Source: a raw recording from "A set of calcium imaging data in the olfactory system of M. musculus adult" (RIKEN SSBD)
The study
In vivo two-photon GCaMP imaging at several stages of the adult mouse olfactory system (sensory neuron cell bodies, their axon terminals in glomeruli, mitral/tufted cell dendrites and cell bodies), comparing activity during nasal airflow and during odors.

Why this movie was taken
It is trial 2 at airflow rate 200 (probably mL/min) in field anterior1, one of repeated trials at rates 50, 100 and 200, apparently to compare airflow strengths. It shows the olfactory bulb of a living mouse, mitral/tufted cell dendrites in glomeruli; GCaMP variant and genotype are not given. Both panels show the same 509 x 509 µm field, 1.99 µm per pixel. Left: fluorescence in gray, fixed contrast, lightly smoothed. Right: dF/F against the mean of 0-9 s, 4 µm blur; black no change, red +30%, yellow +80%, white +150% or more, blue -25%, cyan -50%. There are 104 frames, 0.429 s apart, 0.0 to 44.2 s of a 45 s recording, as a 3-frame running mean, which softens fast changes. Stimulus times are not recorded; onset near 13 s is only inferred from sampled trials of the series, and the offset is unknown. Motion and bleaching are uncorrected. Single sniffs cannot be resolved; fast flicker or banding may be aliasing.

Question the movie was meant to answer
Does calcium in mitral/tufted dendrites change with nasal airflow at this rate, and if so where, when and in which direction?

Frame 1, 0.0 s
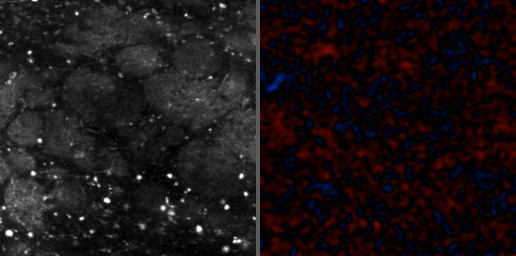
The mitral and tufted cells of the olfactory bulb are at rest here, before the inferred airflow onset. Each principal cell sends an apical dendrite into typically one glomerulus, where its tuft receives glutamate from the axons of sensory neurons that share one odorant receptor. GCaMP in these tufts reports calcium entering through synaptic receptors and with spikes, so each rounded, faintly glowing territory, roughly 60 to 150 µm across, is probably one glomerulus or a few abutting ones. The darker seams between them probably hold unlabelled juxtaglomerular cells, glia and vessels. The small bright spots cannot be identified from one frame; they may be labelled processes or autofluorescent deposits.

Periglomerular and short-axon cells inhibit the tufts, so input can raise or lower their calcium. In other work, many sensory neurons respond to air pressure as well as odor, which is how airflow alone could drive this circuit; the trial tests that at rate 200.

For now, resting calcium differs little from the 0-9 s average: the dF/F map is a fine mosaic of weak rises and falls that mostly ignores glomerular borders, as expected from noise. One patch at the field's edge sits somewhat lower, perhaps from spontaneous activity or slight tissue movement.

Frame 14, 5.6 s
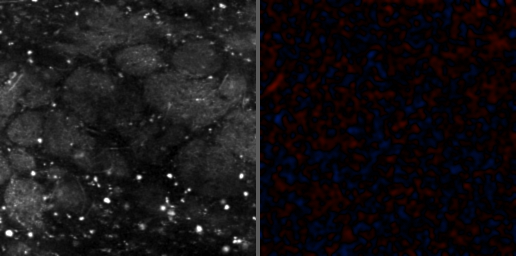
The mitral and tufted tufts stay at baseline, with no sustained glomerular response before the inferred airflow onset. The slight field-wide excess at the start has faded, leaving weak rises and falls around zero. A few glomeruli briefly vary as units by about 5%: a small one near the field's edge is slightly high at 3.9 s and low at 4.7 s, when two others show faint rises that are fading by 5.6 s. Spontaneous or breathing-linked input to tufts sharing a glomerulus could produce this, but the changes are too small and brief to count as responses.

The edge patch noted earlier is better read as a thin process than as a glomerulus. It moves from below to above its average by 1.7 s and stays raised, appearing as a sharper line within the neuropil. Calcium entering one dendrite could do this. A small focus shift remains possible, but the tissue moves less than 0.2 µm in the image plane and the bright spots elsewhere do not follow the process, so a shift is not shown.

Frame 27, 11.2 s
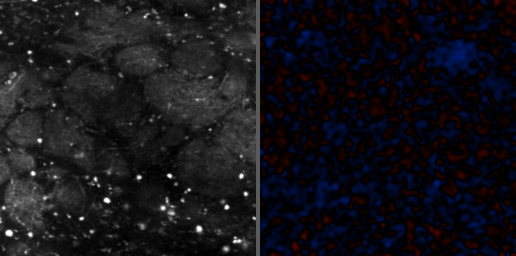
Tufts in one small glomerulus near the field's edge show a brief shared calcium rise before the inferred airflow onset. The territory is slightly low from 6.4 to 6.9 s, turns above average by 7.7 s, fills with a rise of roughly 10 to 15% between about 8.2 and 10.7 s, and is back near baseline by 11.2 s. Its neighbours stay flat, so a spontaneous burst of sensory input, spread among tufts sharing that glomerulus, is probable.

A larger glomerulus across the field goes the other way, with a patchy dip at 10.3 s that covers most of its territory by 11.2 s and averages about 7%. Reduced sensory drive or local inhibition could lower its calcium, but the dip is weak and may not last.

The thin process swings below its average from 6.4 s, fades from view, then reappears by 11.2 s. Its loss and return could be a calcium change in one dendrite or a small focus shift. Bright spots elsewhere do not vary with it and it does not track the small glomerulus, so a shift is a poor explanation for that rise.

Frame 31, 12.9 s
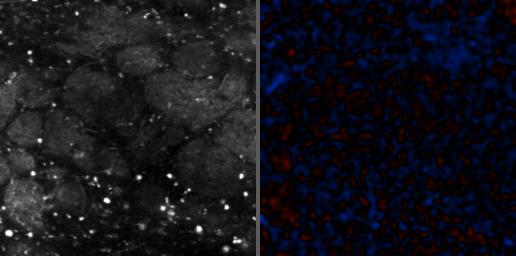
The mitral and tufted tufts are still showing small local fluctuations just before the inferred airflow onset, without a common response. The tufts in one brightly resting glomerulus at the field's edge rise weakly together, by about 4%, filling most of its territory at 12.0 to 12.4 s and breaking into patches by 12.9 s. A nearby glomerulus is raised mainly along one side from 11.6 s and also fades. Brief spontaneous or breathing-linked sensory input probably drives the filled rise, since it respects a glomerular border. It starts too early and fades too soon to be called an airflow response.

The larger glomerulus that dipped stays about 5% below average throughout. Its persistence makes noise less likely, but reduced input, inhibition and slow focus drift all remain possible.

The thin process fades again, clearly below its average by 12.4 s. The tissue barely moves in the image plane and bright spots elsewhere do not follow the process, so changing calcium in one dendrite explains this repeated loss and return at least as well as focus shifts.

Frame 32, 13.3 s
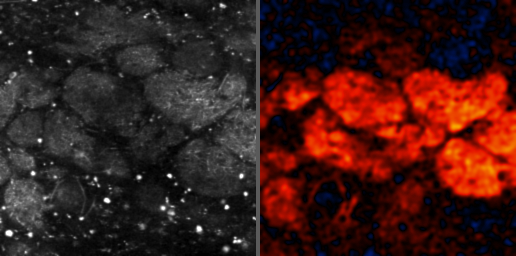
Mitral and tufted tufts across much of the field are now abruptly excited together, the first large response of the trial, matching the inferred airflow onset. Within one frame step, calcium rises by about 30 to 45% in a broad band of glomeruli. The rises stop at glomerular borders and leave the seams near baseline, which points to synaptic drive rather than focus shift. Airflow probably activates sensory neurons of many receptor types, which release glutamate onto the tufts, with external tufted cells perhaps amplifying it. The running mean blurs the true onset and understates the rise.

The glomeruli scanned first in each frame are still near baseline. This need not mean a later response: the rise also grows line by line inside single glomeruli, as expected if excitation began partway through a scan. The slightly low glomerulus that dipped earlier lies in that zone, so its silence says little yet.

Selectivity is clearer elsewhere. The brightly resting edge glomerulus rises by only about 17%, although it is scanned late, while the side-edge glomerulus and a small one beside the brightly resting one stay at baseline. Thin processes curving around that small glomerulus brighten, probably active dendrites passing by. Weak sensory input could explain the unexcited glomeruli, as could local inhibition.

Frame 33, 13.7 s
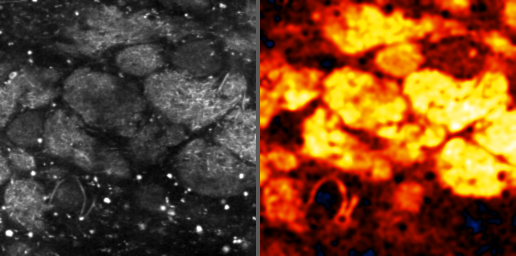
Tufts across most of the field now share the excitation, and glomeruli that were nearly silent a frame ago have joined. Calcium in the first band more than doubles its rise to about 75-105%. A large territory beyond it goes from near baseline to about 75%, and the small oval glomerulus between them reaches about 60%. The late group is the tissue scanned first in each frame, and the lag grows line by line even within single glomeruli. One synchronous onset, beginning partway through a scan and smeared by the running mean, is therefore enough; neither slower input to the second group nor a spreading wave is shown.

The glomerulus that dipped earlier lies in that zone and is now about 15% above baseline, so its low value at 13.3 s is poor evidence for inhibition. Its response is still much weaker than its neighbours'. The small glomerulus stays at or just below baseline while the curved processes around it brighten further, and the one at the side edge rises by only about 4%. Weak airflow sensitivity of their sensory neurons could keep them quiet, as could lateral inhibition by periglomerular and short-axon cells.

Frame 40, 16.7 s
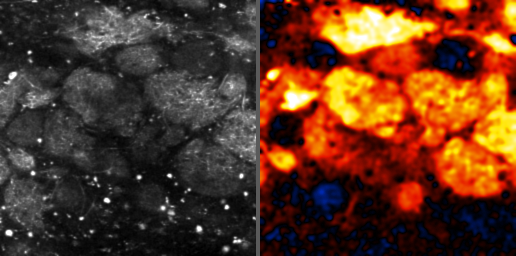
The excitation peaks near 14.6 s, when many glomeruli approach or exceed 150%, then declines at different rates. The brightly resting edge glomerulus peaks earlier, near 50% at 14.2 s, and is near baseline by 15.9 s, while the small oval one falls to about 35% by 16.7 s. A large territory at the opposite edge and a small one at the side still exceed about 120%. A single fading of GCaMP would not readily explain this spread; sensory drive, adaptation and local inhibition probably differ between glomeruli. Whether airflow has stopped is unknown.

Two territories fall below rest, though only slightly. The small glomerulus encircled by curved processes never rises, slips to about -5% by 15.4 s and reaches about -9% by 16.7 s as those processes fade. The one that dipped earlier first peaks near 60%, then falls just below baseline by 16.7 s. Respect for glomerular borders makes this a circuit effect rather than a focus shift. The movie cannot separate inhibition from lost excitatory input. In other work, suppressed calcium in mitral/tufted tufts was nearly always matched by less glutamate arriving (PMC8059884), so withdrawn spontaneous drive is at least as likely as periglomerular or short-axon inhibition.

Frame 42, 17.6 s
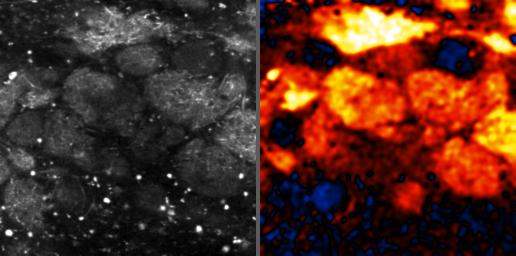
The mitral and tufted tufts are losing their excitation at unequal rates, and the weak suppression holds or deepens very slightly. Calcium in the central glomeruli slides smoothly from about 50-85% to 40-65% above baseline, and the small oval one falls to about 20%. The large territory at the far edge barely changes and still exceeds 120%, so its tufts probably keep receiving strong sensory input or recurrent excitation from external tufted cells. One large central territory stays higher along one side, perhaps because it is two abutting glomeruli with different receptor inputs.

The glomerulus that dipped earlier now sits about 5% below baseline across most of its area, and the encircled one holds near -10%. The brightly resting edge glomerulus also begins to dip in patches, by only a few percent. These changes stay within glomerular borders while tissue beyond the active glomeruli remains near rest, which makes a field-wide focus shift unlikely. Lost spontaneous input or local inhibition could each produce them.

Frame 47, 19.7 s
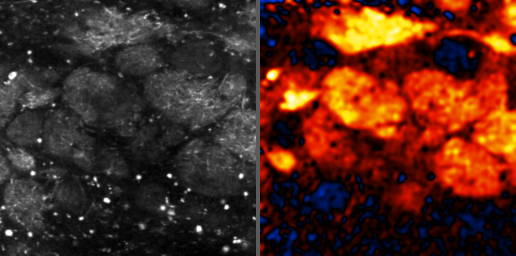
Tufts in most active glomeruli regain some excitation and then slip back, so the decline is not one shared decay. In the large central territory with the stronger side, tuft calcium climbs from about 63% to 78% by 18.9 s, then falls to about 61% by 19.7 s. A small patch against its border, a small glomerulus at the side edge and the large one opposite also rise, cresting between 19.1 and 19.5 s. The far-edge territory falls from about 130% to 90%, and the small oval one rises briefly at 18.4 s before fading to about 10%.

The later a tuft is scanned within a frame, the later its crest appears, and this drift in timing runs through single large glomeruli. That is what a fast rhythm shared by all glomeruli looks like when sampled too slowly. Recurring sensory drive, probably linked to breathing, therefore explains the swing better than opposite changes in input or inhibition between glomeruli. Fresh input makes a simple decay after airflow ended less likely, but does not prove that airflow continues.

The encircled glomerulus stays near -8% and the one that dipped earlier near -4%, without clear deepening.

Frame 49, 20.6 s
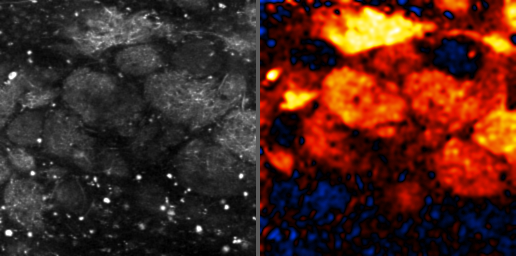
The far-edge territory and the small oval glomerulus beside it show more calcium while most other tufts show less, apparently reversing the pattern seen to 19.7 s. The oval one fills from roughly 11% to 21%, within its borders, and the far-edge territory climbs from about 90% to 100%. Meanwhile the central territories slip to about 50% and the small glomerulus at the side edge falls from about 65% to 42%.

Irreversible adaptation cannot explain the earlier decline in these two glomeruli, so sensory drive is still recurring. The opposition between groups is probably not real, however. The two rising glomeruli are scanned earliest in each frame, and the timing of the swing drifts steadily with scan line, even inside the large central territory. A single breathing-linked rhythm, shared by all these tufts and sampled too slowly, would produce this apparent alternation without different breathing phases or alternating inhibition.

The encircled glomerulus holds near -8% and the one that dipped earlier near -4%. The brightly resting edge glomerulus is only about 3% below baseline, too little to show that suppression is spreading.

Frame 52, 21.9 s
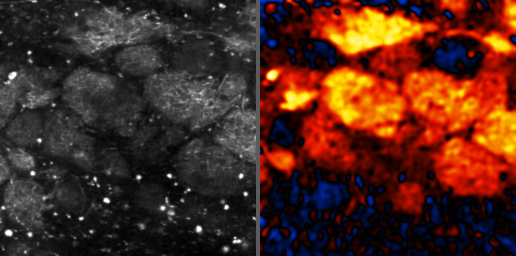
The central tufts regain excitation while those of the small oval glomerulus fade again, completing a second swing of about 3 s. Calcium in the large central territory with the stronger side climbs from about 50% to 65% above baseline by 21.5 s, then levels off. The small patch against its border rises from about 42% to 63%, and the neighbouring large glomeruli rise more modestly. The oval glomerulus peaks near 26% at 21.0 s and slides back to about 17%, and the far-edge territory drops from about 104% to 83%.

Two cycles make recurring sensory drive more convincing than one-off adaptation. The swing reaches later-scanned tissue progressively later, by far more than a real 3 s rhythm would over one scan. A rhythm near 2 Hz, slightly slower than the frame rate, predicts both the 3 s beat and this drift. Breathing at about 2 Hz, driving all these glomeruli nearly together, is therefore probable, although no respiration record confirms it. Separate breathing phases or alternating inhibition are not needed.

The encircled glomerulus stays near -9% and the one that dipped earlier near -4%. The brightly resting edge glomerulus remains only patchily low.

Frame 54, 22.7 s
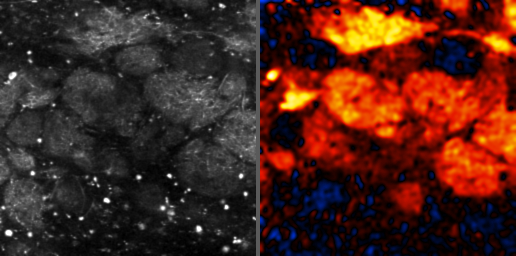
The central tufts lose excitation again, so their latest rise was brief. Tuft calcium in the central territory with the stronger side slips from about 67% to 51% above baseline, and the large glomerulus beside it falls from about 48% to 36%. Across a thin seam from another declining glomerulus, a large neighbour holds near 35-38%, which argues against field-wide dimming.

That neighbour is scanned later in each frame, and its delay continues the line-by-line drift of the earlier swings. An undersampled breathing rhythm shared by these glomeruli therefore explains the lag without different input timing or weaker inhibition there. The small oval glomerulus and the far-edge territory, scanned first, sit at another apparent phase of the same cycle: the oval one fades to about 13%, and the far-edge territory drops to about 74% and levels off.

The encircled glomerulus is still about 7% below rest, slightly less than before, and the one that dipped earlier stays near -4%, with no rebound as their excited neighbours weaken.

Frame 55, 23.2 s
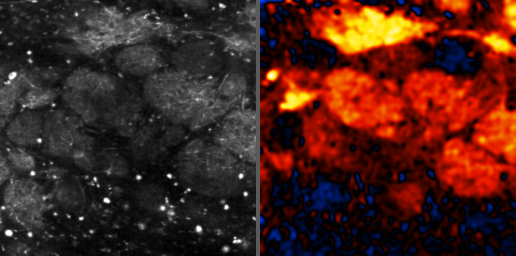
The central tufts keep losing excitation, and the large neighbour that held out at 22.7 s now slips too. Calcium in the central territory with the stronger side falls from about 51% to 44% above baseline, and the small patch against its border drops from about 57% to 45%. The adjoining large glomerulus fades with them, while the lagging neighbour falls from about 37% to 30%. The one-frame lag matches its later position in the scan, so it is not evidence for slower or later sensory input.

The far-edge territory, scanned first, instead rises from about 74% to 84%, which argues against field-wide dimming. Its tufts probably still receive breathing-linked drive, seen at a different apparent phase because of the slow scan. Whether this decline is the next trough of that rhythm or the start of a lasting loss of drive cannot yet be told.

The encircled glomerulus and the one that dipped earlier stay weakly suppressed, near -8% and -5%, without rebound. Their low calcium is therefore not simply tracking the present activity of the central glomeruli.

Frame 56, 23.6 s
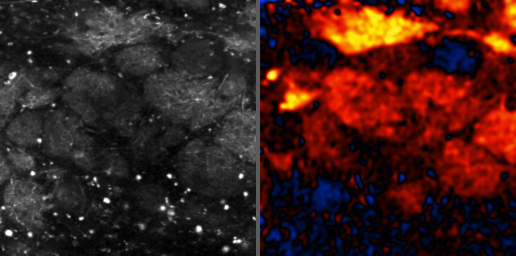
The central tufts lose excitation faster and now fall together, including the neighbour that had lagged. Calcium in the central territory with the stronger side drops from about 44% to 29% above baseline. The adjoining large glomerulus, the lagging neighbour and the glomerulus beside it at the field's edge lose about a third to a half of their rises, each within its borders. This is deeper than the troughs of the earlier breathing-like swings, so it suggests a shared lapse in sensory drive, perhaps because airflow is ending. Shared inhibition is also possible, and GCaMP's own decay would slow any sharper drop.

The far-edge territory slips from about 84% to 70% and the small side glomerulus from about 84% to 66%, smaller shares than in the centre, so uniform dimming cannot explain the change. Part of the difference may only be scan timing, since the far-edge territory has been at another apparent phase of the rhythm.

The glomerulus that dipped earlier is low by about 7%, slightly deeper than before, and the encircled one is little changed near -9%. Their weak suppression therefore outlasts the central activity so far, as lost spontaneous input or slow inhibition could allow.

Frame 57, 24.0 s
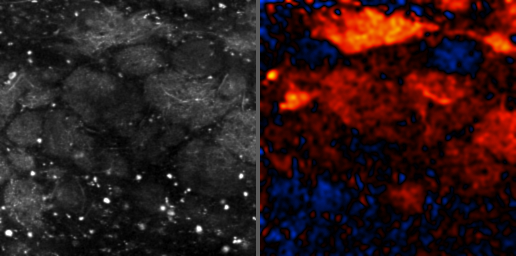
The tufts now lose excitation in nearly every active glomerulus, including the far-edge territory. Its calcium drops from about 70% to 47% above baseline in one frame step, the small side glomerulus falls from about 66% to 45%, and the central territories sink to about 10-20%. This shared fall fits a common loss of sensory drive, most likely because airflow has ended, although a longer gap between breathing-linked inputs is not excluded. A weakly active glomerulus among the suppressed ones holds near 15%, so uniform dimming is not enough.

Within one central glomerulus, a curved process stays near 40% as the surrounding neuropil fades. It was already bright while the glomerulus was excited, and the tissue hardly moves in the image plane at this moment, so a dendrite retaining calcium is more likely than a process drifting into view. A small axial shift cannot be fully excluded.

The brightly resting edge glomerulus is about 4% below baseline over parts of its area, beside the still-suppressed encircled one. Lost spontaneous input, or inhibition outlasting excitation, could leave this dip.

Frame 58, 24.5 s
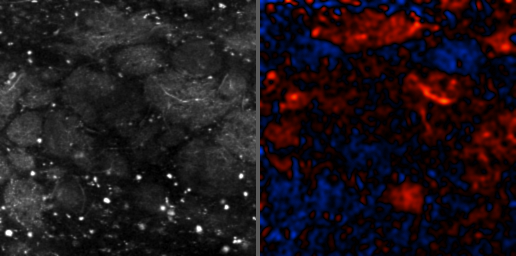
Tufts in the most strongly driven glomeruli are now abruptly losing their remaining excitation, and the central ones are almost back at rest. Calcium in the far-edge territory drops from about 47% to 12% above baseline, the small side glomerulus falls from about 45% to 18%, and the central territories break into weak patches near zero. Such a fast, shared fall fits a loss of sensory drive better than gradual adaptation, so airflow has probably ended, although a pause between breathing-linked inputs is not excluded.

The weakly active glomerulus among the suppressed ones instead edges up to about 17% and fills its borders, and one at the side edge reaches about 8%. Relief from inhibition by their formerly active neighbours could do this, or a response to the end of airflow itself, but both gains are small. The curved process holds near 40% and stands out more sharply mainly because the neuropil around it has emptied of calcium.

The established suppressed glomeruli stay 6 to 9% below rest, and dim tissue beside the far-edge territory dips by about 8%, perhaps through lost spontaneous input or lingering inhibition.

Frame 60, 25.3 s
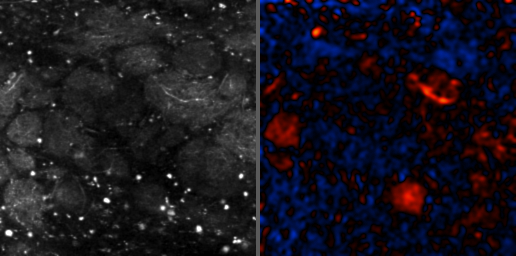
The tufts driven during the inferred airflow have now returned to rest, while two other glomeruli gain calcium. The far-edge territory falls from about 12% to baseline by 24.9 s and stays there at 25.3 s, and the small side glomerulus keeps only a spot of signal. This completes the collapse, making a lasting loss of sensory drive, and so airflow offset, more likely.

The glomerulus among the suppressed ones climbs to roughly 20%, and the one at the side edge, which airflow hardly excited, to about 12%, each filling its borders. Their steady growth could be release from lateral inhibition, rebound firing or a late input of their own. In repeat trials at a quarter of this flow rate, the neighbours' excitation is over by about 18 s, yet the side-edge glomerulus still rises near 24-25 s. Its rise therefore seems tied to airflow offset rather than to its neighbours falling silent.

The encircled glomerulus eases to about -4%, but the one that dipped earlier and the dim territory beside the far edge remain about 9 to 10% below rest. Lingering inhibition or lost spontaneous input could keep them low. The curved process stays near 40% while the tissue barely moves, so a dendrite slow to clear calcium is more likely than focus drift.

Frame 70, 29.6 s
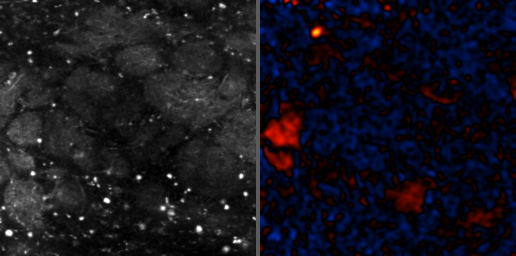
A few glomeruli carry activity after the inferred offset, while most strongly driven ones stay near rest. Tuft calcium in the side-edge glomerulus, which airflow hardly excited, climbs to roughly 20% by 28.3 s and holds. The one among the suppressed glomeruli stays near 20% until about 28 s, then fades to about 10%, and another near a corner reaches about 10% around 27.5 s before falling. Rebound firing, disinhibition or a response to airflow offset could drive these, each glomerulus recovering at its own pace or receiving its own late input.

The side-edge glomerulus's small neighbour across a thin seam differs. Airflow drove it strongly, and it now reaches about 20% at 28 s and slips to about 14%. It also burst before airflow, so renewed spontaneous input is a better explanation for it than an off-response.

The curved process fades slowly, as clearing of dendritic calcium would allow. The thin edge process dips below average while the edge pair stays high, so a focus change does not readily explain the pair. A compact spot, raised since airflow began, brightens to about 80% near 27 s; it may be a juxtaglomerular cell body. The encircled glomerulus is back at rest by 27 s, and the one that dipped earlier recovers more slowly, so their suppression is ending.

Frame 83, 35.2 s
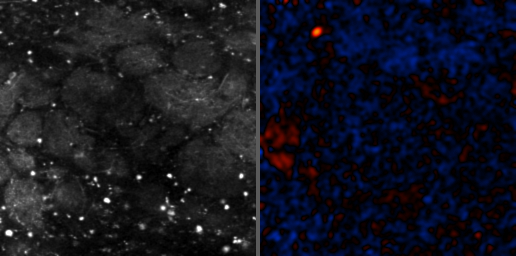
The activity after the inferred offset is ending at different rates in each glomerulus. The larger side-edge glomerulus holds near 17-20% until about 31.3 s, then fades to about 5% in patches, while the one among the formerly suppressed glomeruli declines slowly from about 10% to near baseline. This gradual return fits waning rebound firing, disinhibition or offset response as the circuit settles.

The small glomerulus across the seam behaves differently. Its tufts fall to baseline by 30.5 s, refill to about 20% at 32.6 s and 30% at 34.3 s, and sink to about 12% by 35.2 s. A single decaying rebound cannot explain that; recurring spontaneous or breathing-linked input is probable, since its larger neighbour fades throughout and it also burst before airflow. The thin edge process is near its average when this glomerulus is quiet and lower when it is active, so focus drift is not fully excluded for this member of the pair.

The compact spot stays raised at about 35-55%, and two round glomeruli dip by 7 to 9% by 35.2 s, too little to call renewed inhibition.

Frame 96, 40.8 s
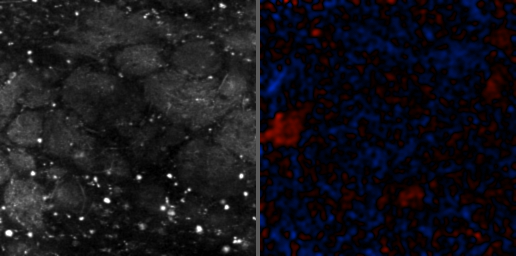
Activity late in the trial now comes and goes separately in a few glomeruli. Tufts of the larger side-edge glomerulus stay patchy near 5% until 37.3 s, refill to about 14% above baseline by 39.5 to 39.9 s, and ease to about 9% by 40.8 s. Those of its small neighbour peak first, near 28% at 36.9 to 37.3 s, fall to around 10% through 40.3 s, and are back near baseline by 40.8 s. A third glomerulus, away from this pair, shows only a faint rise of about 4 to 7%.

With different timing on either side of a thin seam, separate spontaneous or breathing-linked inputs are more probable than one fading rebound, although intermittent release from inhibition remains possible. The thin process is low at 36.9 s, when the small glomerulus is active, and again at 40.8 s, when it is quiet, which weakens focus drift as its cause.

The compact spot flickers and then drops from about 40% to 12% by 40.8 s; its cell may be falling silent or moving out of focus.

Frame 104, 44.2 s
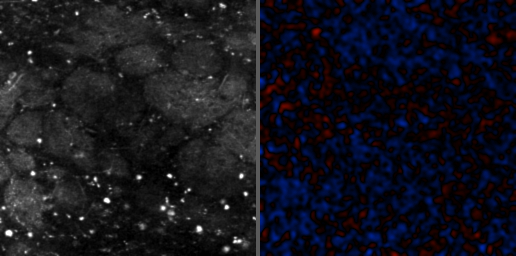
The late activity in mitral and tufted tufts dies away, and the trial ends with the circuit near rest. The larger side-edge glomerulus fades to about 4% above baseline by 42.0 s, holds faintly until 42.9 s, then loses its signal by 43.8 s. Its small neighbour refills to about 15% at 42.0 to 42.5 s and is almost back at baseline by 43.3 s, while the third glomerulus fades from about 6% to nothing by 42.9 s. This repeated, separate activity well after the inferred offset favours spontaneous or breathing-linked input over a lingering airflow response, although intermittent disinhibition remains possible.

The thin process returns to its average as the pair fades, so a focus shift may contribute to their final loss. The brightly resting edge glomerulus dips by about 5%, as does other tissue by less; mild inhibition, bleaching or drift could do this. The compact spot keeps a rise of about 15%, so its cell had not simply fallen silent.

Overall, airflow at this rate probably excites most glomeruli and weakly suppresses a few, and its end is followed by late activity in a small number.

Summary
Sensory neurons sharing an odorant receptor converge on a glomerulus and excite mitral/tufted tufts there; periglomerular and short-axon cells inhibit them. GCaMP reports the tufts' net calcium. Before 13 s, only weak local fluctuations appeared. At 13.3-13.7 s, tufts in most glomeruli were excited, and the small delays between them follow the scan, so one synchronous onset is enough. Many approached or exceeded 150% at the 14.6 s peak, then declined unequally. From 17 to 23 s the remaining excitation swung with an apparent 3 s period whose timing drifts with scan line; breathing-linked drive near 2 Hz, sampled too slowly, probably produces it. At least two glomeruli fell weakly below baseline, by about 10% and 5%, through lost spontaneous input or local inhibition. Between 23.2 and 25.3 s excitation collapsed, suggesting that airflow had ended. A few glomeruli were then raised to about 10-20% by 25-28 s, perhaps through rebound, disinhibition or a response to offset. Separate, staggered activity, probably spontaneous or breathing-linked, continued in some until about 43 s. By 44.2 s the tufts were near rest, with a broad dip of about 2%.

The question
Yes: dendritic calcium changes, mainly upward. The movie answers where, when and in which direction fairly clearly, but attributes this to airflow only partly. Most glomeruli rise at 13.3-13.7 s, peak near 14.6 s and stay raised for about 10 s, against the quiet 0-9 s baseline. The rises fill glomerular territories. At 21.9 s the encircled glomerulus and the one that dipped earlier are weakly suppressed while neighbours remain excited. By 24.5 s most excitation has gone, and a few weak responses persist or grow. Three other trials at this rate repeat the onset, sustained phase and collapse in the same field. In two trials at rate 50 the first peak is similar but the excitation is nearly over by about 18 s, so the sustained phase probably depends on rate. Suppression of the encircled glomerulus varies between trials and is slight in some. Stimulus times are missing, so the onset is inferred and the offset is read from the collapse itself. Odor contaminating the air cannot be excluded.

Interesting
First, one side-edge glomerulus is patchily below baseline at 21.9 s but raised by about 8% at 24.5 s and 20% by 28 s. All repeats examined show the late rise. At rate 50 it also comes near 24-25 s, long after neighbouring excitation has ended, so it seems tied to airflow offset rather than to release from those neighbours. I am fairly sure of the reversal, less of its cause; recorded airflow times and local GABA receptor block would test it.

Second, thin curved processes around the encircled glomerulus brighten at 13.7 s while its interior stays quiet, then fade. They may be dendrites bound for active glomeruli, or belong to cells surrounding this one. I am fairly sure of the contrast, unsure of their identity; sparse labelling with volume imaging could trace them.

Third, the far-edge and small oval glomeruli seem to alternate with the central ones at 20.6 and 21.9 s, but the phase shifts steadily with scan line, even inside single glomeruli, and again in repeat trials. A rhythm of about 2 Hz common to all of them predicts this, so different breathing phases are not shown. I am fairly confident of the sampling effect, less that the rhythm is breathing; faster imaging with a respiration record would settle it.

